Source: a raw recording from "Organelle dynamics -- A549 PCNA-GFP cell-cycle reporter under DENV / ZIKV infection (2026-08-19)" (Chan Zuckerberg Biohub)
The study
Live A549 human lung adenocarcinoma cells, endogenously tagged with PCNA-GFP, were left uninfected (well B2) or infected with dengue virus (B3) or Zika virus (B4), both at MOI 5, and imaged in 3D on the mantis label-free and light-sheet microscope. 70,000 cells were seeded per well; 25 fields were filmed per condition.

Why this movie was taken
It is one dengue field (well B3) from a collection following a cell-cycle reporter during infection; it was not chosen for what it shows and may be uneventful. Left panel: PCNA-GFP in white, a reporter of DNA replication foci in S phase. Right panel: label-free phase of the same field, one plane. No channel reports which cells are infected. 67 frames, 30 min apart, from 5 h to 38 h after infection; 0.227 µm per pixel. Virus was added before filming. Fluorescence is a projection that may not span the cells' whole depth, shown at gamma 0.55 with fixed contrast; the brightest parts can saturate. Bleaching, drift and focus are uncorrected. Fields of one well may overlap and are not independent replicates.

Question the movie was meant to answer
How do PCNA pattern and intensity, cell division, and cell shape and survival behave over time in a dengue-exposed culture, for comparison with the uninfected and Zika wells?

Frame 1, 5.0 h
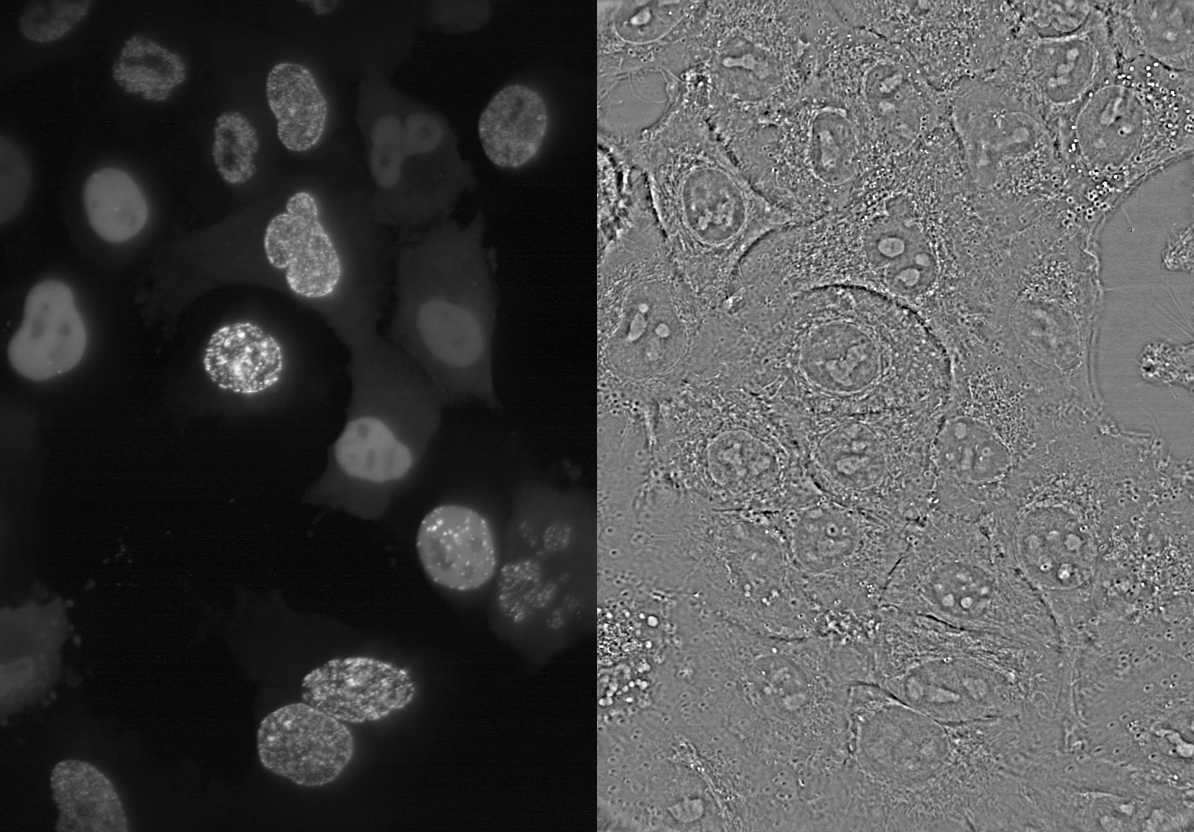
These A549 lung carcinoma cells are cycling asynchronously, and at 5 h their nuclei already span several replication states. PCNA is the sliding clamp that encircles DNA and tethers polymerases. Tagged at its own locus, it is diffuse in the nucleus in G1 and G2 and gathers into foci where forks are active: typically many fine ones in early S, then foci at the nuclear rim and around nucleoli, then few, large ones in late S.

Here several nuclei are finely speckled, consistent with early-to-mid S. The round central nucleus carries coarser, brighter foci, probably mid-to-late S, and one below it has sparse, large spots over a diffuse background, suggesting late S. Smooth nuclei with dark nucleoli are in G1 or G2, which one frame cannot separate. Several nuclei plain in phase show almost no PCNA-GFP, perhaps untagged or very low-expressing cells. Lobed and fragmented-looking nuclei show that some irregularity already exists.

Dengue replicates its RNA on ER membranes in the cytoplasm, so it does not need host DNA synthesis, but infection stress could alter cycling or survival. At this stage most cells are spread and attached, with distinct nucleoli, but one rounded cell cut off by the left edge has PCNA spread evenly through it, so it is probably already in mitosis. Nothing identifies infected cells, so this is the starting point for later change.

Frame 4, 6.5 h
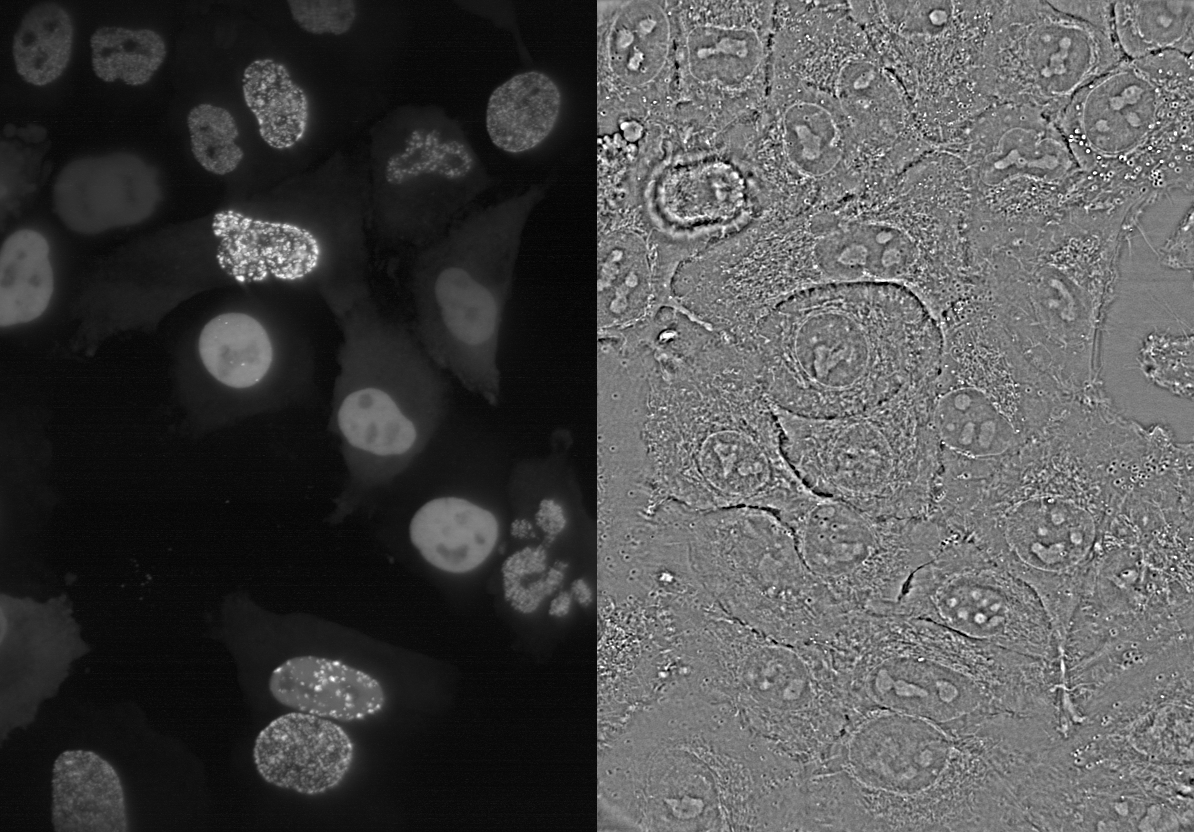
The cells are moving through S phase and into mitosis, so replication in this field is not broadly stalled. In the central round nucleus, PCNA foci coarsen, thin to scattered dots by 6.0 h and are almost gone at 6.5 h. The nucleus stays bright, which suggests clamps are unloaded as the last forks finish and return to the soluble pool, marking entry into G2. The late-S nucleus below it lost its foci by 5.5 h, and the upper nucleus of the touching pair is now thinning to a few large spots. The lobed nucleus is advancing too, its fine speckles becoming brighter and coarser.

Two smooth nuclei reveal their phase. The dim, lobed one gains foci by 6.0 h, so it was probably in G1 and has entered S. Another was in G2: its PCNA spreads through the whole cell by 6.0 h as the nuclear envelope breaks down. By 6.5 h that cell has rounded and contains two separate dark bands, probably sister chromosome sets that exclude PCNA as they move apart in anaphase. The rounded cell at the left edge has become two lobes by 6.0 h and is blebbing at 6.5 h, as expected if it has just divided.

The fragmented nucleus keeps its foci. None of this shows which cells are infected.

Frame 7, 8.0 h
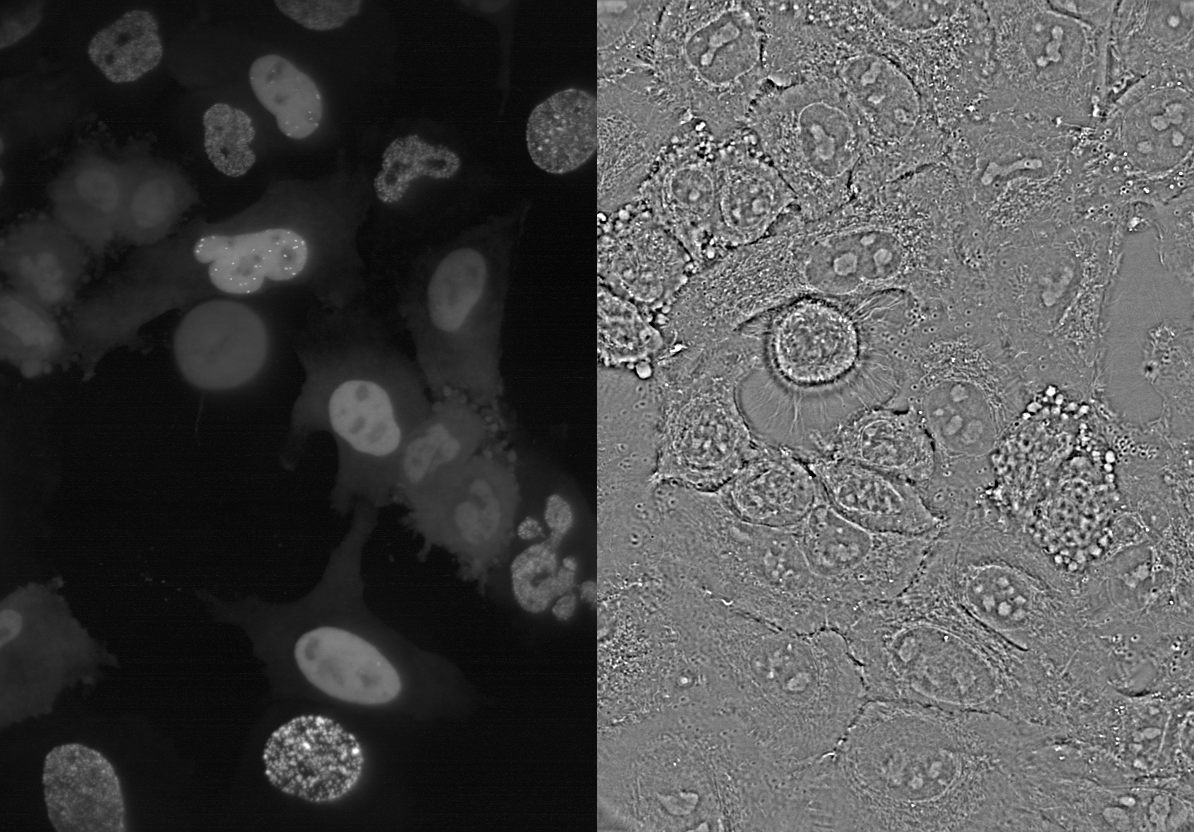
The culture is dividing briskly: at least five cells complete mitosis in 1.5 h, so any dengue effect has not blocked cell-cycle progress here. The earlier mitotic cell splits by 7.0 h. Two smooth nuclei, at the left edge and beside the fragmented nucleus, prove to have been in G2: PCNA floods the rounded cells, then returns to paired nuclei by 8.0 h. These daughter nuclei are dim, probably because reimport is incomplete. The daughters bleb heavily, but re-forming nuclei favour post-mitotic cortical contractility over apoptosis.

Two cells with almost no PCNA-GFP round up and yield four daughters, so low signal does not mean arrest.

The central nucleus loses its last foci by 7.0 h and is mitotic at 8.0 h, held by retraction fibres, implying a short G2. The lobed nucleus drops from dense foci to sparse dots after 7.0 h. The upper nucleus of the touching pair has finished S, and its partner's foci are coarsening.

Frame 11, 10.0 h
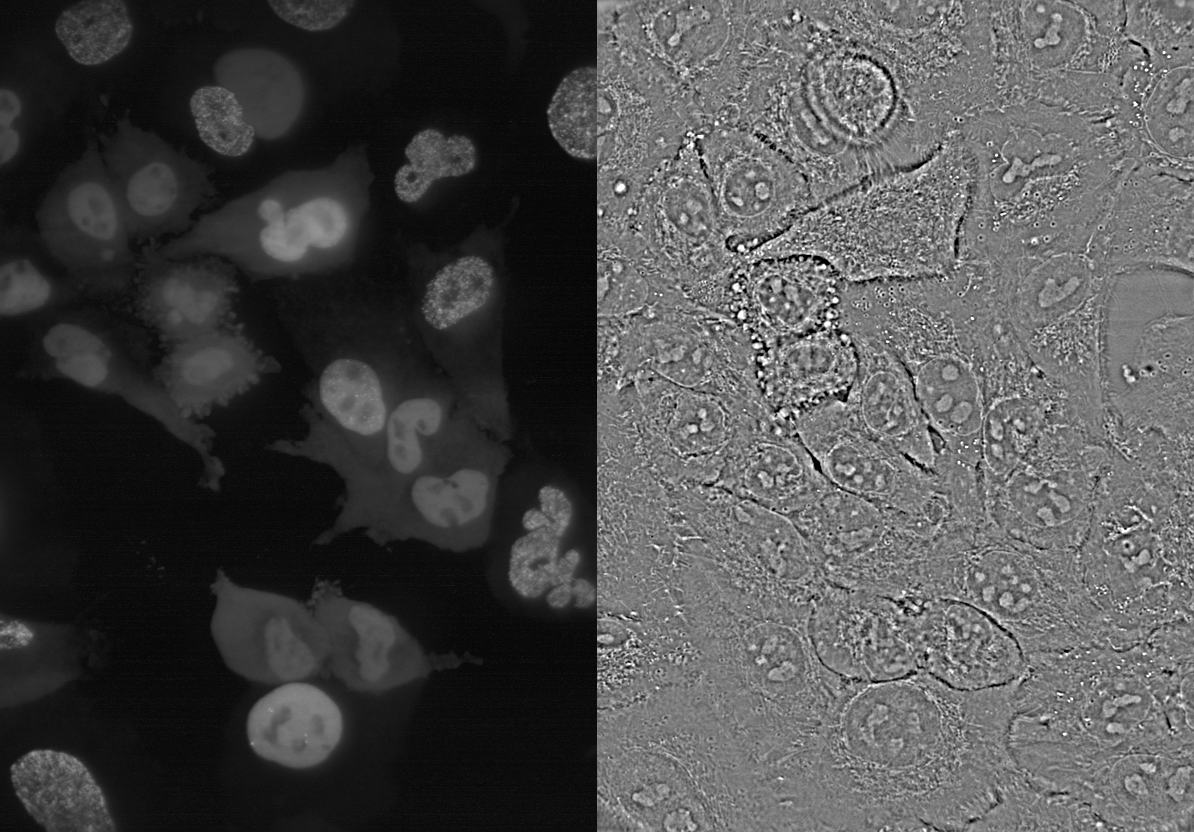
The culture keeps passing through S, G2 and M, and daughters survive, so infection still imposes no evident block here. The central mitotic cell splits by 8.5 h. The upper nucleus of the touching pair follows: PCNA floods its rounded cell at 8.5 h, it divides by 9.0 h, and daughter nuclei have re-formed by 9.5 h. Earlier daughters have flattened and stopped blebbing, with PCNA concentrating in their nuclei, which supports post-mitotic contractility over apoptosis.

S-phase exit is abrupt. The pair's partner fires its brightest, largest foci until 9.0 h, then almost all vanish by 9.5 h. The top nucleus had already shed nearly all its foci by 8.0 h; the last few fade by 9.0 h and its cell is mitotic at 10.0 h, a G2 of one to two hours. The lobed nucleus clears its foci by 9.5 h, and its cell is now retracting, probably into mitosis.

Smooth nuclei gain foci at 8.5 h (right of centre), about 9.5 h (lower left edge) and 10.0 h (near the bean-shaped daughters), most likely S entry from G1, though repair foci remain possible for the last, bright one.

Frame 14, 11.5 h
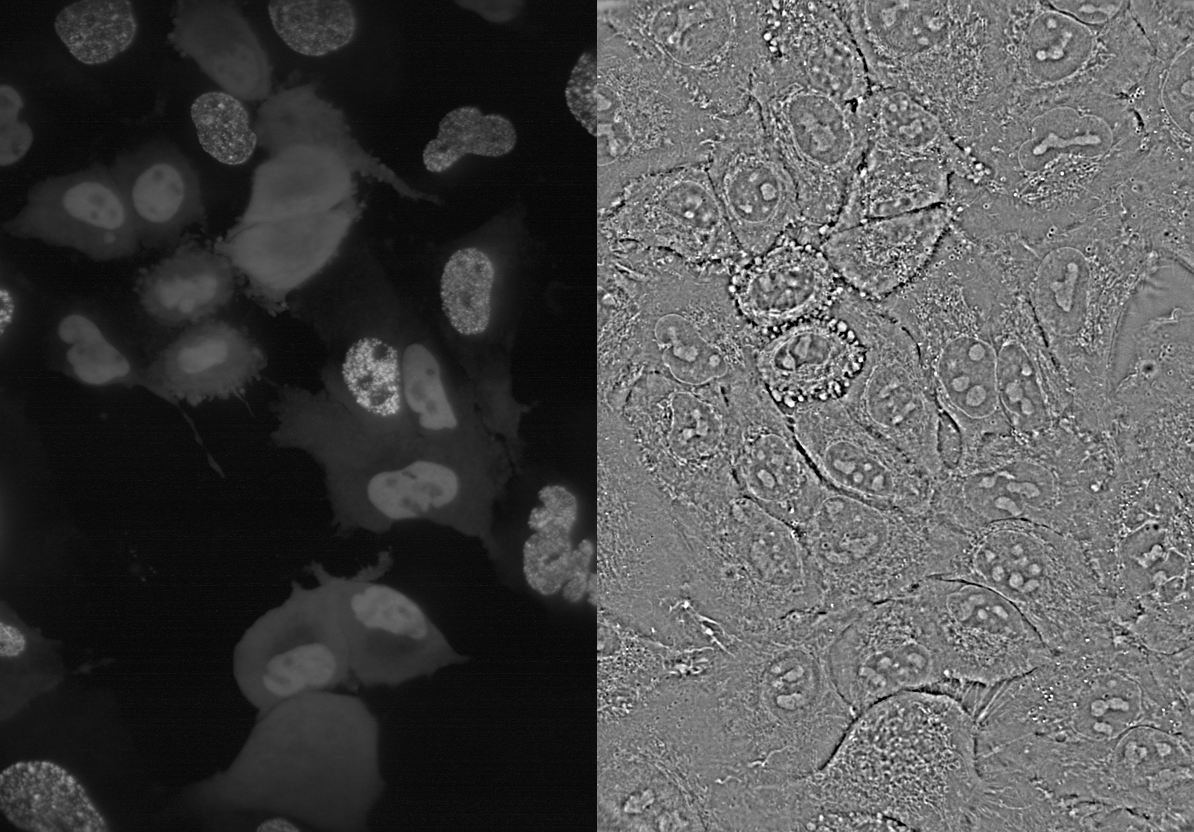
Replication and division continue, and the strongly lobed cell now divides in two, so an irregular nucleus did not prevent bipolar cytokinesis. Its envelope opens by 10.5 h, spreading PCNA through a rounded cell. A furrow separates the daughters by 11.0 h, and by 11.5 h they are respreading before clear nuclear PCNA returns. The top mitotic cell splits by 10.5 h and its daughters flatten within the next hour. The lower bright nucleus loses its residual foci by 10.5 h, then releases PCNA into its retracting cell by 11.5 h, so G2 lasted only about one to two hours.

The nucleus beside the bean-shaped daughters fills with bright foci by 10.5 h and they stay dense, favouring S phase over localised repair. The smooth daughters beside it are probably in G1. The lower daughter pair concentrates PCNA in its nuclei, supporting gradual reimport.

The central daughters still bleb about three hours after division, perhaps from slow respreading or early stress; their nuclei remain intact.

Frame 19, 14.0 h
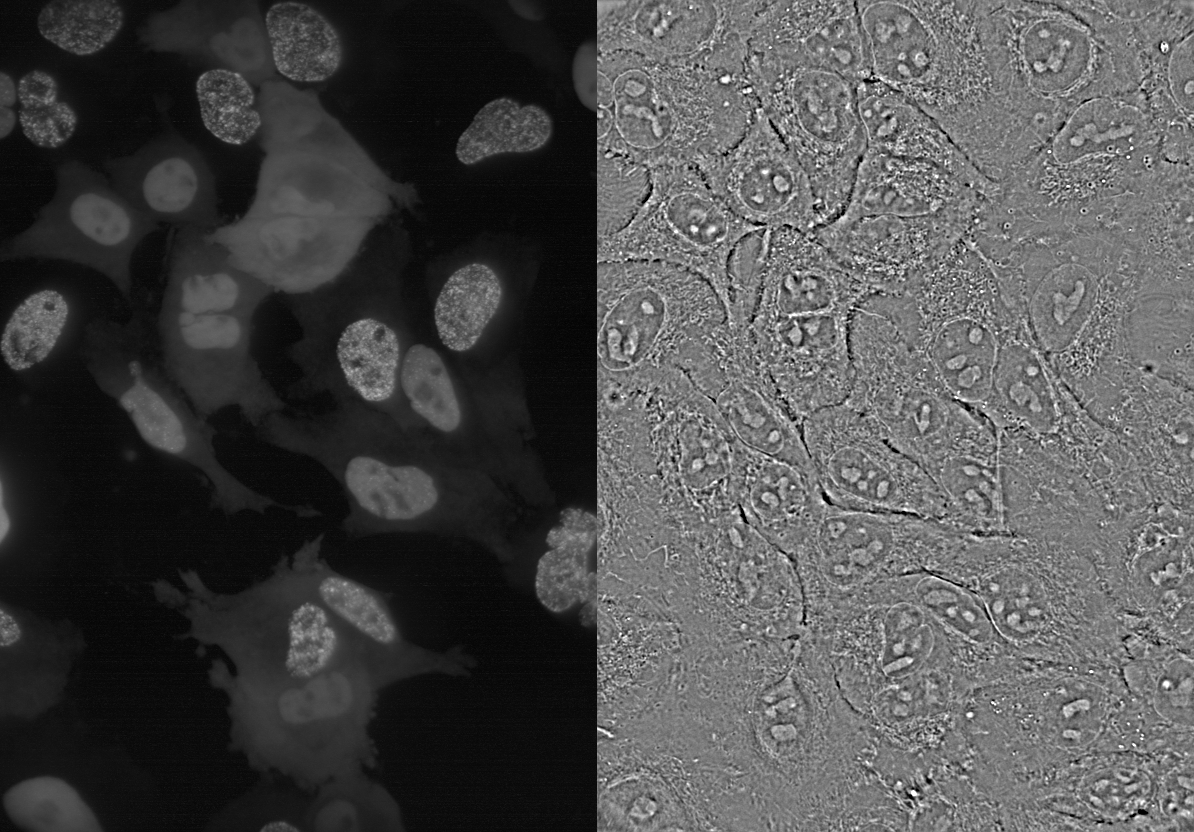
New nuclei are entering S phase while the earlier cohort finishes, so any infection still has not closed the G1/S gate in this field. In the lower daughter pair, one nucleus gains bright PCNA foci by 13.0 h and the other by 14.0 h, showing that neighbouring, probably sister, cells start replication on different schedules. Fine foci also emerge in the elongating bean-shaped nucleus at left and, more weakly, in the smooth nuclei right of centre, suggesting early S. The lower-left nucleus thins to sparse, large late-S foci by 12.5 h and is smooth at 13.0 h.

The lower mitotic cell divides by 12.0 h, and one daughter has a re-forming nucleus by 14.0 h. The central daughters stop blebbing and flatten, favouring slow respreading over early death. They were two separate bodies until 12.0 h, but by 13.0 h their nuclei lie pressed together inside one outline, so the furrow has probably regressed to leave a binucleate cell, though a thin boundary could be hidden. A small PCNA-containing body stays beside their nuclei and may be a micronucleus or nuclear bud. The lobed cell's daughters have spread, but their nuclei barely exceed the cytoplasm in PCNA about three hours after division, implying unusually slow nuclear recovery.

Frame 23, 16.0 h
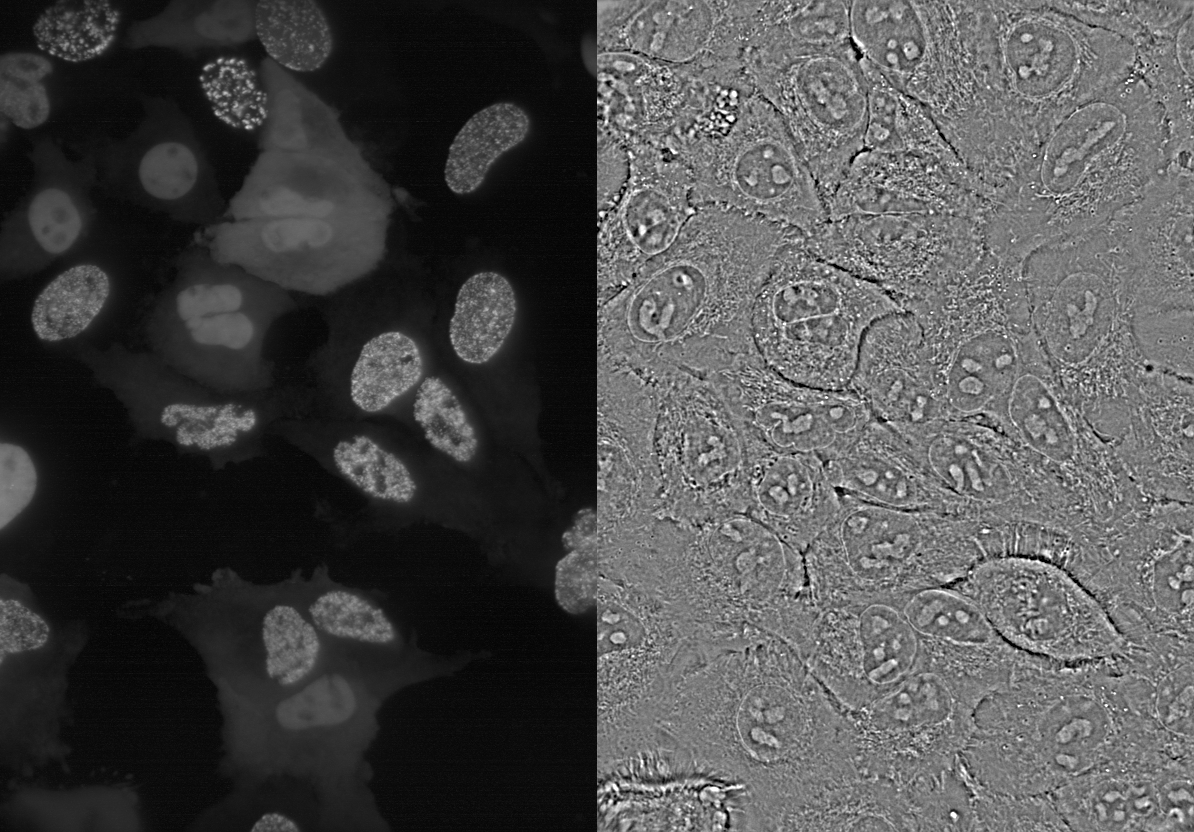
Several G1 nuclei cross into S phase almost together, so replication licensing and firing remain intact in these cells. The two nuclei right of centre and the elongated one at left go from faint or no PCNA foci to dense, bright foci within 30 min, by 14.5 h, and keep them. This confirms the suspected early S. Further along, the nucleus beside the top of the large, dim-nucleus daughters coarsens to big, bright foci by 16.0 h, indicating progress toward late S, while the lobed, fragmented nucleus at the upper left edge loses its foci, so it has probably completed replication.

The smooth lower-left nucleus was in G2: its cell rounds on retraction fibres by 15.5 h as PCNA disperses. A nearly PCNA-negative cell retracts similarly at 16.0 h, probably entering mitosis.

The lobed cell's daughters now have clearer nuclear PCNA, so recovery is slow but not absent. The central daughters remain smooth, and the adjacent small PCNA-containing body persists, favouring a micronucleus or bud from missegregated chromatin.

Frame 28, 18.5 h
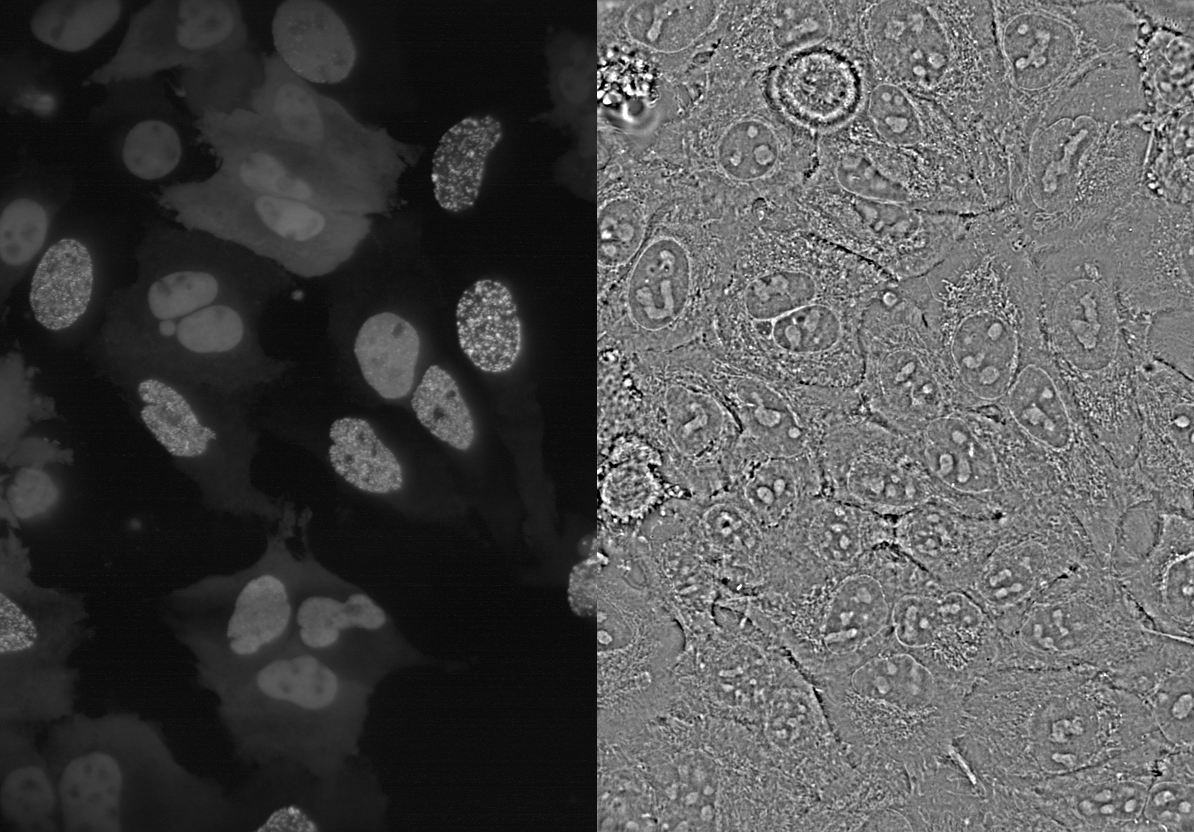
Nuclei are now leaving S phase in two different ways. The top coarse-focus nucleus does so normally: its large foci vanish by 16.5 h and its cell is rounded in mitosis at 18.5 h, a G2 of about two hours. The two right-hand nuclei are on the same path, thinning to brighter, sparser spots. In contrast, the foci of one nucleus right of centre fade by 17.0 h, about 6.5 h after they appeared, without ever gathering into few, large ones.

The lower pair does the same: its foci fade by 17.5 and 18.0 h, only about 3.5 and 5 h after they became obvious and again without a late-S pattern. Faint earlier foci may have been missed, but replication has more likely stopped early. One of these nuclei then constricts into a dumbbell, probably under cytoskeletal or cytoplasmic pressure.

The smooth left-edge cell was in G2: PCNA disperses by 17.5 h, and a nucleus is re-forming by 18.5 h. Several nearly PCNA-negative cells also divide.

At the upper left edge, a bubbly cell rounds up as the fragmented nucleus disappears. Death is possible, but blebbing mitosis is not excluded. The central cells' small PCNA body is now distinct, favouring a micronucleus.

